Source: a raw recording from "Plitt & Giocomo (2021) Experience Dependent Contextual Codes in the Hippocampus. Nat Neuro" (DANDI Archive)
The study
Head-fixed mice run virtual-reality tracks whose appearance is blended between two extremes (morph 0 and 1) during two-photon imaging of hippocampal CA1 through an implanted cannula. The study asks how prior experience shapes the coding of position and context.

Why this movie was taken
It is one of many recordings collected to compare training histories; nobody chose this excerpt for what it shows. Awake wild-type male mouse R6, rare morph group (trained largely on the extremes). Neurons in the CA1 pyramidal cell layer express jGCaMP7f (AAV1-syn), brighter as calcium rises with firing. Left: fluorescence. Right: same field, rise above each pixel's clip median divided by local noise; active cells are bright spots, fine speckle is noise. 140 frames, 0 to 44.95 s, about 0.32 s each (5 raw frames averaged, 2x2 binned, rigidly aligned, smoothed over neighbouring frames). Brief events are blurred; steady activity is hidden at right. Scale not recorded. Lap 44 (morph 0.5) 2.8-38.4 s; reward 23.2 s (360 cm); lap 45 (morph 1) from 42.4 s. Licks 16.7-16.9 and 23.2-24.4 s. Slow or stopped about 8-14, 22-28 and 30-36 s; otherwise mostly running.

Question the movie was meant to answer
Which cells change in fluorescence, when, and does this relate to track position, running, reward or track appearance?

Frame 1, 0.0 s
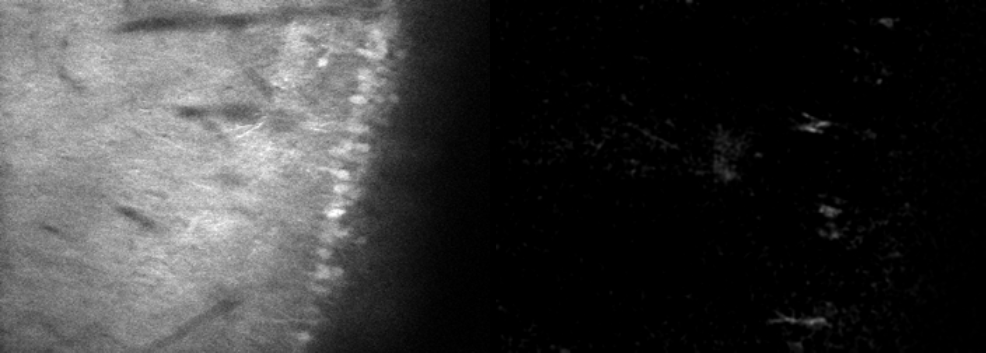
This field cuts through hippocampal CA1. A narrow band of pyramidal cell bodies separates a broad neuropil of dendrites and axons, crossed by unlabelled dark blood vessels, from a dim zone beyond; whether the neuropil is stratum oriens or radiatum, and whether the dim zone lacks sensor or simply lies outside good focus, can't be told from this frame. Pyramidal cells integrate entorhinal and CA3 input under local inhibition, and in other work many fire as place cells, in restricted stretches of track. Spikes admit calcium, which brightens jGCaMP7f and then clears over some hundreds of milliseconds. The experiment asks whether such firing follows position, running, reward or the blended track appearance.

The mouse is still about 3 s from starting lap 44, and activity is sparse. A pair of cell bodies midway along the band exceeds its own baseline, as do thin, branching processes on the neuropil side of the band, one group near its upper part and one near its lower end. These are probably dendrites carrying calcium from synaptic input or back-propagating spikes. A faint, bushy patch within the neuropil may be shared activity of many fine processes, though slight tissue movement could contribute. Other cell bodies are bright in raw fluorescence but silent at right, so their brightness probably reflects sensor level or steady calcium rather than a new burst.

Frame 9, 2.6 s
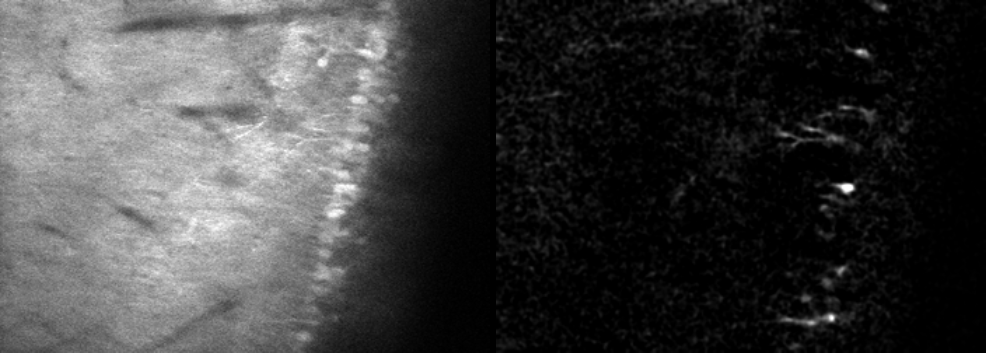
As the mouse nears the start of lap 44, a different set of CA1 cells becomes active. One pyramidal-layer cell just above the earlier pair switches on by about 1.0 s, strengthens until roughly 2.3 s, then holds, and it is brighter in raw fluorescence too. A climb lasting over a second suggests repeated spikes adding calcium faster than it clears, even allowing for the smoothing. The pair beside it fades, so this is not a shared rise along the band.

Near the band's upper end, another cell body and an attached process brighten. Among the upper dendrites, activity passes from the first branches, brightest near 0.6 s, to a forked neighbour still strengthening at 2.6 s. The lower process peaks near 1.0 s and is already dimming as a round spot, perhaps a soma, grows at its band end. The process leads by over a second, so spikes from that spot cannot explain its early signal, and the two may be separate neurons. Smaller cell-body signals join nearby.

The bushy neuropil patch fades as faint speckle spreads; diffuse input or slight focus drift could explain the latter. These cells may have fields near the track's end or start, or respond to running; one pass cannot tell.

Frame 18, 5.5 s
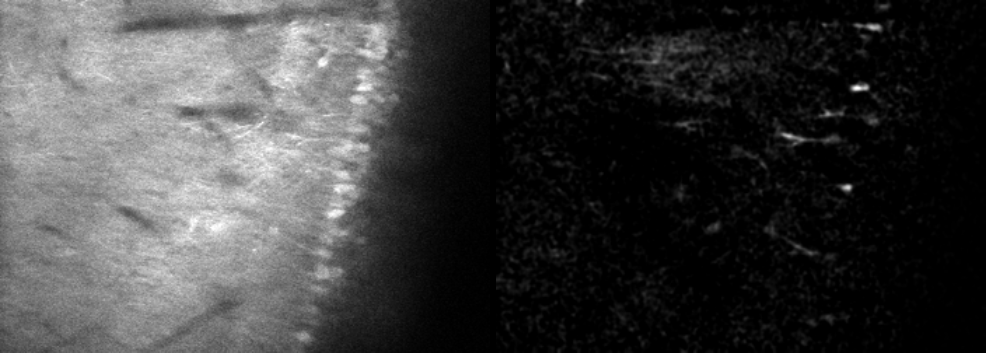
CA1 activity passes from one set of cells to another as the mouse begins lap 44. The mid-band cell dims steadily from about 3.2 s as calcium clears, though a remnant persists. The round spot at the lower end peaks near 3.2 s, about two seconds after the process beside it, and falls to half about a second later than the process does; both are nearly gone by 5.2 s. That offset fits two neighbouring neurons better than one. Near the upper end, the earlier cell weakens while a neighbour toward the band's tip brightens from about 3.6 s; another, just above the branching dendrites, appears by 4.5 s and is strong at 5.5 s. Such turnover would suit successive place fields, but one pass cannot separate position from elapsed time or running.

The forked dendrite stays active throughout, outlasting these somata, so it probably receives repeated input or spikes. A fine process appears lower in the neuropil by 4.5 s.

From about 4.5 s the upper neuropil brightens in parallel streaks while speckle elsewhere thins. This could be shared fibre activity, but running-related focal shift is at least as plausible.

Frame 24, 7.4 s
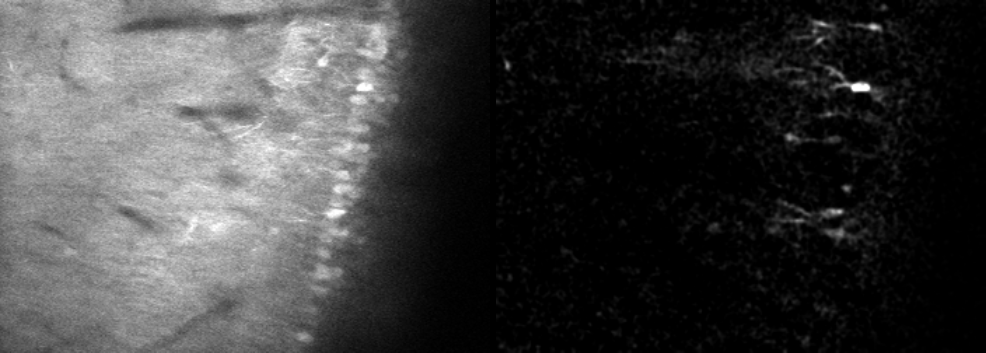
One CA1 pyramidal cell now dominates as the mouse runs on through early lap 44. The soma just above the forked dendrite keeps strengthening until 7.4 s and brightens clearly in raw fluorescence, so it is probably firing repeatedly. From about 6.1-6.5 s, curved processes light up and converge on this soma, probably its own dendrites carrying back-propagating spikes. Their later appearance need not mean slow spread, because thin processes need more calcium to rise above noise.

Just below the fading mid-band cell, a pair of somata brightens from about 6.5 s with processes converging on it, at or near the pair active at 0 s. Processes near the band's upper tip also join the cell still active there. The forked dendrite meanwhile fades, leaving a compact spot near its fork.

This handover still fits successive place fields, though one pass cannot show it. The upper neuropil streaks weaken, so they do not track this soma's rise; changing input or focus remains possible.

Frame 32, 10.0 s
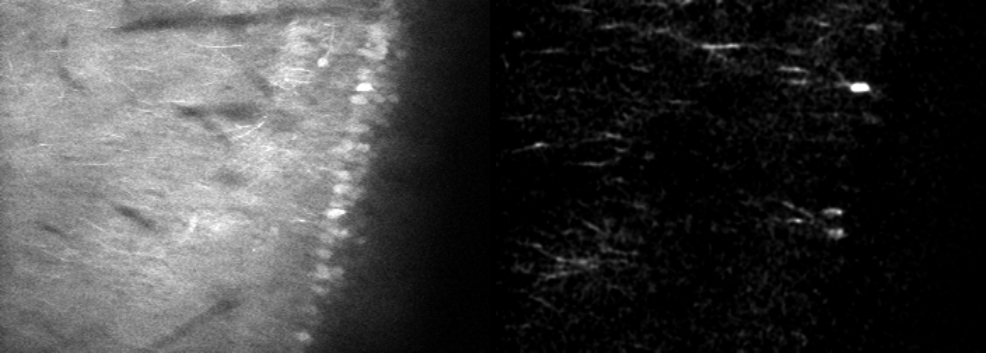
As the mouse slows from about 8 s, CA1's active pyramidal cells give way to widespread activity in fine processes. The soma above the forked dendrite stays at the display's ceiling, so any decline is hidden there, but in raw fluorescence it peaks near 9.1 s, and its dendrites weaken after that, perhaps as firing eases. The mid-band pair peaks around 8.4-9.1 s with its dendrites, then dims; the brightest processes appear to join the lower soma. The tip cell and the spot near the fork also fade.

A thin fibre appears faintly in the upper neuropil at 9.1 s. By 9.7-10.0 s many long fibres, including a spray lower down, brighten far from the band and in raw fluorescence. Few new somata join, so these may be axons or dendrites of cells outside the plane. In other work, stopping favours synchronous hippocampal events and some interneurons, but neither is identified here. Vessels and somata look little changed, which weakens but does not exclude a focus shift.

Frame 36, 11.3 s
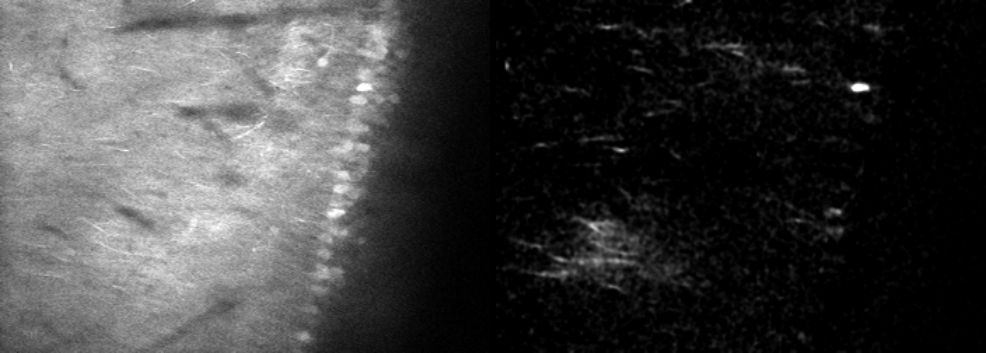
While the mouse stays slow or stopped, strong somatic activity in CA1 narrows to the soma above the forked dendrite, still at the display ceiling. The mid-band pair and its dendrites keep dimming, as expected while calcium clears without much new firing, and no new soma clearly joins.

The neuropil changes unevenly. Several upper fibres fade from about 10.7 s, while the lower spray strengthens and gains a diffuse haze by 11.3 s. Local input to many fine processes could produce this, the haze being branches too thin to resolve. Far more processes brighten than dim, and vessels keep their contrast, so real calcium entry is more likely than a simple focal shift, which should dim about as much structure as it brightens. Along one lower fibre, fixed beads brighten one after another toward the band over about a second. That is far too slow for a spike, but it could be successive local dendritic events. In other work, CA1 interneuron dendrites show localized as well as spreading calcium signals during immobility (PMC6428725), though these fibres are unidentified. A slight focal tilt could mimic part of the pattern, so the link to stopping remains provisional.

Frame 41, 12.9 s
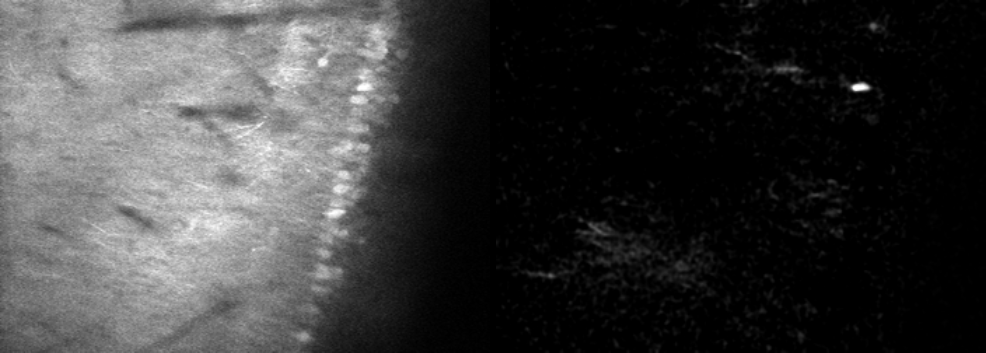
Activity in the lower CA1 neuropil comes to a brief peak and dies away while the mouse is still slow or stopped. The tangle of fine processes strengthens until about 12.0 s, even as the long fibres around and above it fade, then falls to a faint remnant by 12.9 s. The roughly one-second decline suits calcium clearing after a shared burst of input or firing, perhaps in a dense arbor whose soma lies outside the plane. However, the haze also extends toward the band as its core dims, so a focal shift still cannot be excluded. Because the decline precedes the return to running near 14 s, low speed alone does not sustain this signal.

The soma above the forked dendrite stays at the display ceiling but looks somewhat dimmer in raw fluorescence, so its calcium is probably falling. The mid-band pair almost vanishes. Faint curved processes beside it and a weak soma near the upper tip appear by 12.9 s, too close to noise to call new firing.

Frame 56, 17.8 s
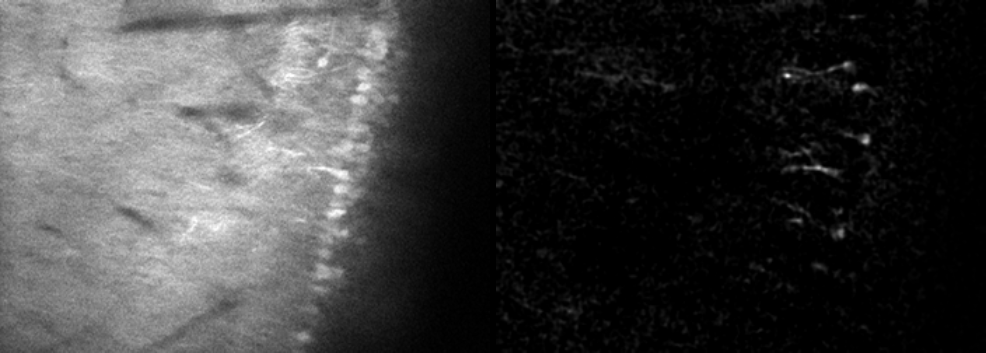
As the mouse runs again from about 14 s, CA1's active cells turn over. The soma above the forked dendrite only now drops below the display ceiling, but in raw fluorescence it has fallen steadily since about 9.5 s, with no faster fall when running resumes. It takes over seven seconds to lose half its rise, while neighbouring somata lose half in about two to three seconds and jGCaMP7f clears in some 0.3 s after a visual response in cortex (PMC10060165). Slow clearance alone is therefore unlikely; tapering spikes probably continued through the stop. In other work, CA1 place cells fire on at reduced rates while the animal stands in their field (PMC13400744).

After a quiet spell near 15.5 s, a mid-band process appears by 16.2 s; by 17.8 s it is bright in raw fluorescence, and several somata along the band brighten, some with attached processes. These are probably pyramidal cells with back-propagating spikes. The unrewarded licks at 16.7-16.9 s fall within this rise, but the process brightened first, so licking did not start it.

The lower haze partly revived at 13.6-13.9 s and vanished by 14.6 s. Its loss coincides with running, as a state change or focal shift would predict.

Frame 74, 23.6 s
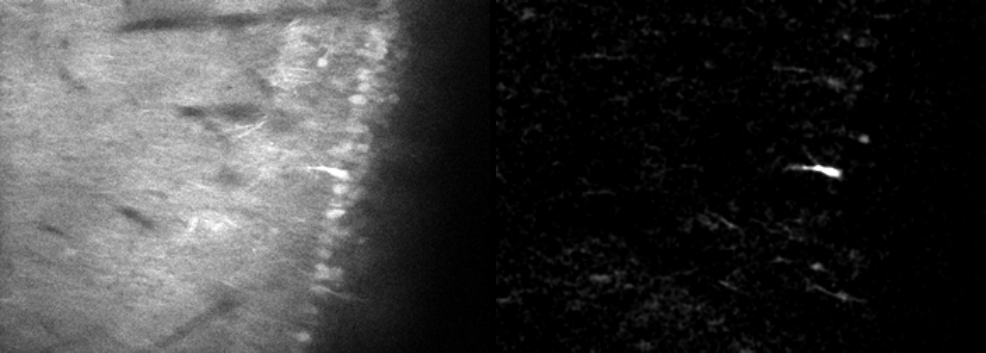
One CA1 pyramidal cell outlasts its neighbours as the mouse approaches and receives reward. The mid-band process active since 16.2 s proves to belong to a soma, which brightens strongly by 19.7 s with a tapering dendrite and side branch. The soma stays near display ceiling and brightens in raw fluorescence, while the finer branches thin somewhat by 23.6 s, as expected if calcium lingers longer in the larger soma. Repeated firing is likely. Because this rise began well before the 23.2 s reward, reward or reward licking cannot have started it; a pre-reward place field or anticipation could.

The soma just above peaks around 19.7-20.7 s and then declines, a lower-band soma peaks near 19.7 s and fades faster, and the upper group dims too, all before reward. Fine neuropil processes reappear from 21.7 s, strongest near 22.3 s as slowing begins, along with one crossing the lower band; a faint lower haze joins only near 23.0 s. This recurrence strengthens the link to slowing, but both neural state and focal shift remain possible.

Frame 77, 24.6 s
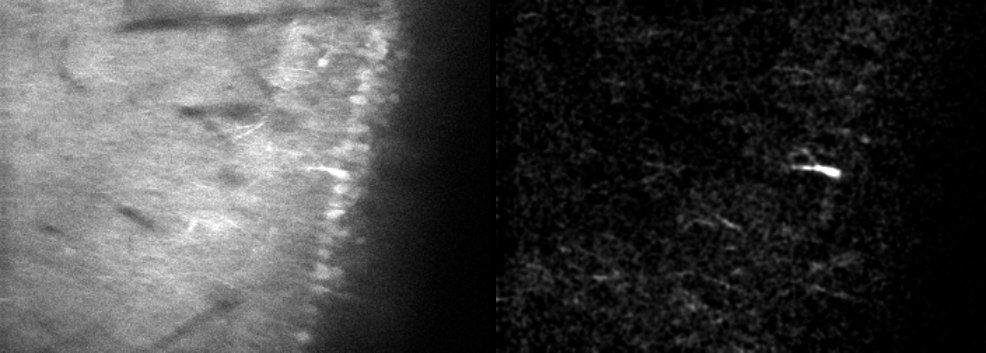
No CA1 soma clearly switches on as the mouse takes its reward, slow or stopped and licking until 24.4 s. The dominant mid-band cell stays at the display ceiling, so a modest change in its firing would be hidden. The far end of its main dendrite shortens slightly, as if calcium were clearing from the thinner part first, yet by 24.6 s a faint arched process appears beside its side branch. That could be renewed dendritic calcium, or a branch moving into the focal plane.

The small soma just above it, the lower-band soma and the process crossing the band all fade, so they are not sustained by reward or licking. Short fibres in the neuropil persist weakly.

Weak, grainy signal spreads from the lower neuropil across most of the field by 24.6 s. Diffuse input during consumption is possible, but so broad a rise, with fine processes changing together, more probably includes tissue movement from licking or stopping.

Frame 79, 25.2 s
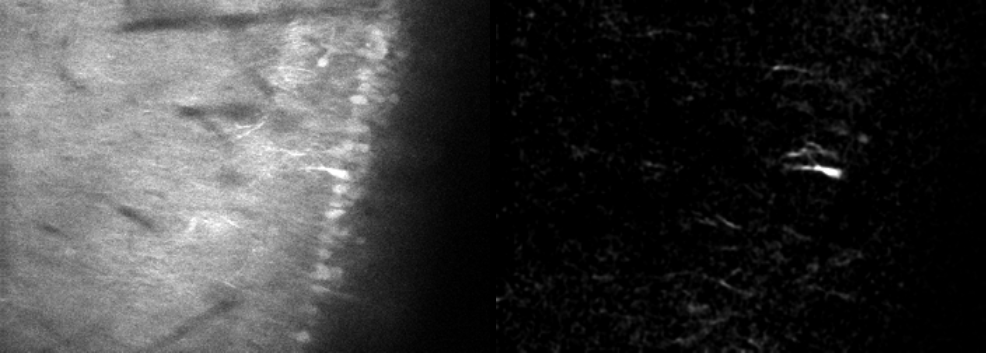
Fine processes beside the dominant CA1 cell gain signal while the mouse stays slow or stopped after its last reward lick. The arched process brightens through 24.9 s and, with a second branch beneath it, stands out by 25.2 s, when a thin process there is also brighter in raw fluorescence. Since the grainy signal over the field falls over the same interval, this rise is local, not part of that diffuse change. It may be dendritic calcium from new input or spikes, but the dominant soma's bright patch narrows and changes outline, so a small focal shift bringing a branch into the plane remains plausible. The branches may belong to a neighbouring cell, because no clear junction with the dominant soma shows.

The grain largely clears within about 0.6 s, soon after licking ends at 24.4 s, which suits lick-linked movement, though brief diffuse input could also decay this fast. Lower fibres mostly thin and weaken, and no new soma clearly joins.

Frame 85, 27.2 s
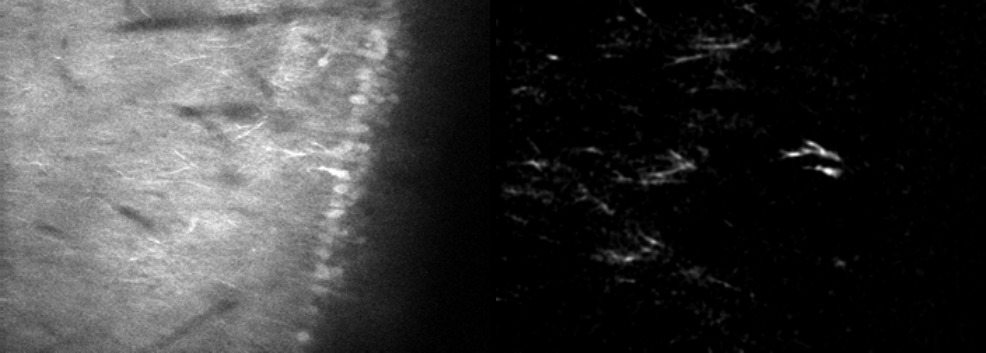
Activity in CA1 returns to fine processes deep in the neuropil while the mouse stays slow or stopped, about two seconds after its last reward lick. From 26.2 s, several separate clusters of fibres, in the upper, middle and lower neuropil far from the band, brighten together and are plainer in raw fluorescence by 27.2 s. This resembles the recruitment at 9.1-10.0 s, also during slowing but without reward, so reward is not required. The clusters keep their shape as they strengthen over about a second, which favours shared calcium entry into fixed processes. A slow focal drift could still reveal them, especially as other fine processes fade meanwhile.

The dominant soma's signal shrinks and its main dendrite largely disappears, probably as firing eases and calcium clears. The arched branches beside it instead strengthen and reach toward the band. This opposite trend suggests a neighbouring cell's dendrites, though a plane shift could also exchange them. Only a weak, small spot appears along the lower band.

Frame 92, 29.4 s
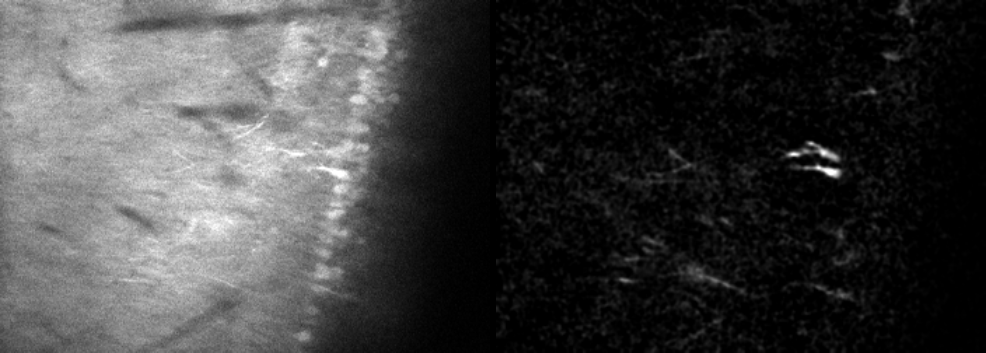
Fine-process activity deep in the CA1 neuropil peaks around 27.5-27.8 s and then decays as the mouse starts moving again near 28 s. The upper, middle and lower clusters fade over about a second and a half, which fits calcium clearance. Their loss on moving off repeats that of the lower haze near 14 s, so the link to slowing grows stronger, though neural state and focal shift remain unresolved.

Not all processes follow. A hazy patch with a tapering process, low in the neuropil, strengthens through 28.8-29.1 s while its neighbours fade; it could be a dendrite with fine branches or a slightly defocused cell.

The dominant mid-band cell looks brighter and regains its dendrite by 29.4 s, but in raw fluorescence its soma gains only about 4%, no more than quiet somata along the band, so renewed firing is not shown. The arched branches peak near 29.1 s after climbing since about 24.6 s and meet an elongated body of their own in the band, so they probably belong to a neighbouring cell recruited after reward. A process crossing the lower band and weak signals near its upper end appear by 29.4 s.

Field-wide grain returns from 29.1 s without licking, so licking is not required for it.

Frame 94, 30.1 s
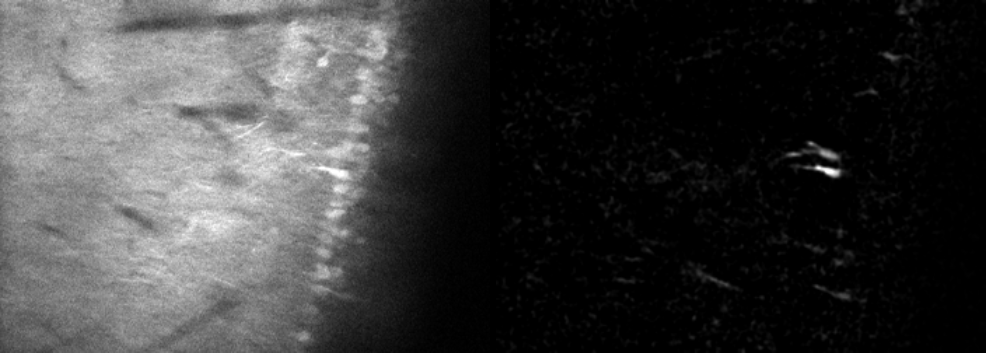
Activity in CA1's deep neuropil keeps dying away, while the dominant mid-band cell and its surroundings hold on as the mouse's short run ends near 30 s. The forked fibre in the middle neuropil and the short fibres below it dim steadily to near noise by 30.1 s, which suits calcium clearing without new input. The low hazy patch fades faster than its tapering process. That fits fine branches clearing calcium sooner than a thicker dendrite, though the haze was also nearer to noise.

The dominant soma stays bright in raw fluorescence with its dendrite attached, so its firing probably continues or has only just eased. The arched branches dim modestly, most at their far end. The process crossing the lower band persists, as do weak signals near the upper end.

The field-wide grain clears within about 0.6 s, again pointing to brief movement or shared diffuse input. The deep fibres have not returned with this new slowing, but earlier they lagged it by a second or more.

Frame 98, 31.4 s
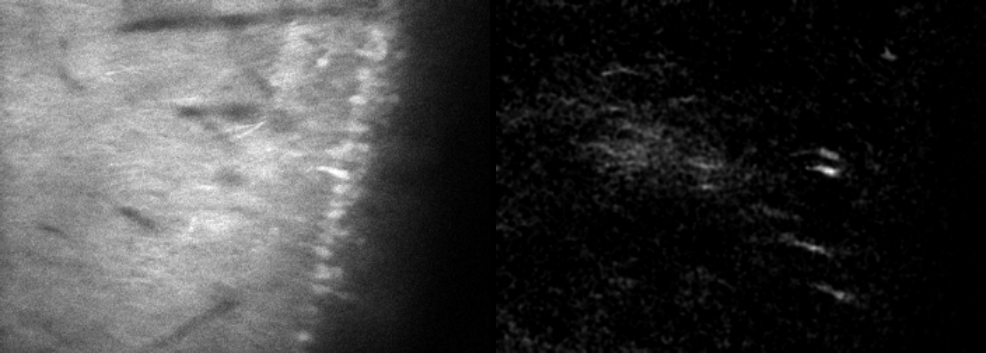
As the mouse slows or stops again from about 30 s, diffuse activity spreads through CA1's upper-middle neuropil while the mid-band cells quieten. After a quiet moment at 30.4 s, a haze emerges by 30.7 s and strengthens through 31.4 s, with several thin fibres brightening in fixed places within and above it. Shared input to many fine dendrites or axons would fit, and no licking is recorded here. The haze lies away from the earlier lower patch, so slowing does not always recruit the same processes. Some fine fibres also change in raw fluorescence, but vessel outlines keep their contrast and few processes dim, so local activity is rather more likely than a focal shift, without excluding it.

The dominant soma shrinks and loses its dendrite, and the arched branches shorten to a stub, probably as calcium clears. In contrast, a process just inside the lower band appears from 30.4 s and brightens, and the process crossing the band below it strengthens later, so the decline is not shared. Neither clearly joins an active soma.

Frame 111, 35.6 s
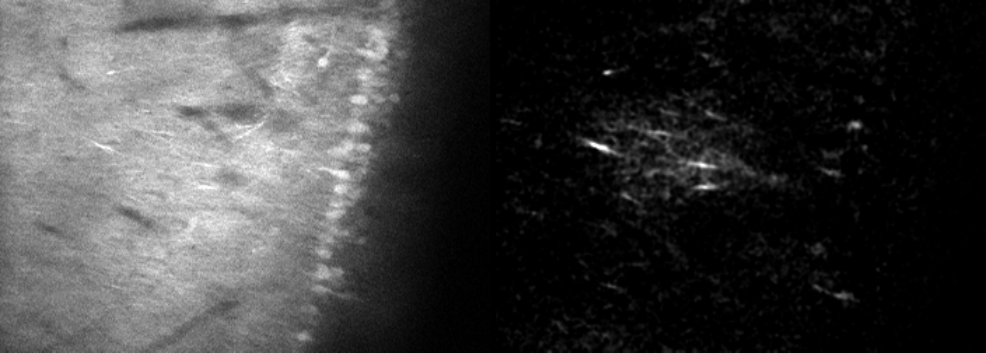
While the mouse stays slow or stopped, CA1's upper-middle neuropil remains active for over four seconds, and its haze resolves into distinct fibres by 32.7 s. That outlasts a single jGCaMP7f transient, so either repeated input to many processes or a focal plane held during the stop must sustain it. The haze survives as the field-wide grain clears, so the two are separable. Two short fibres stay bright in fixed places, favouring real calcium, yet the uppermost fibre and the one farthest from the band shorten to compact bright segments. The uppermost then dims, while the far one strengthens through 35.6 s and is plainer in raw fluorescence. Such mixed changes could be local dendritic or axonal activity, or tilted processes slipping through the plane.

The band runs differently. The dominant cell fades to a trace. The lower-band process peaks around 32.0-33.6 s with a bright spot at its band end, possibly a soma, then declines. A small soma above the dominant cell emerges weakly from 32.7 s. No reward or licking explains these changes.

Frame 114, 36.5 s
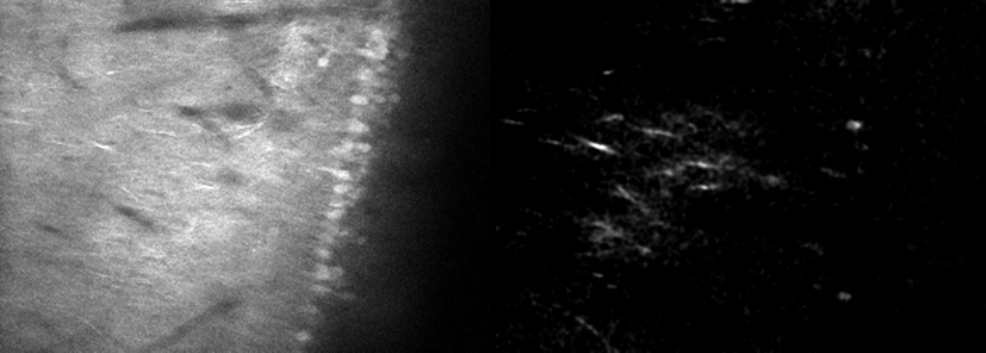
CA1's active fine processes spread toward the lower neuropil late in the stop. The mouse has scarcely moved on, advancing only from 436 to 441 cm between 36 and 38 s. The upper haze thins, and the two short fibres nearer the band and the uppermost one dim. Meanwhile a branching patch, barely detectable at 35.6 s, strengthens through 36.5 s, and an oblique fibre above it lengthens. Staggered input to separate processes could do this. Fibres far from the band also become plainer in raw fluorescence and a curved process emerges as others fade, so slow focal drift could contribute, though far more processes brighten than dim. Because the patch grows before any sustained advance, it fits rather than breaks the association between deep neuropil activity and slow periods.

In the band, the small soma above the formerly dominant cell strengthens slightly, probably from continued firing. The process crossing the lower band shrinks to a spot, consistent with calcium clearing along it or the process leaving the plane. Field-wide grain clears even as the patch strengthens, so the two are again separable.

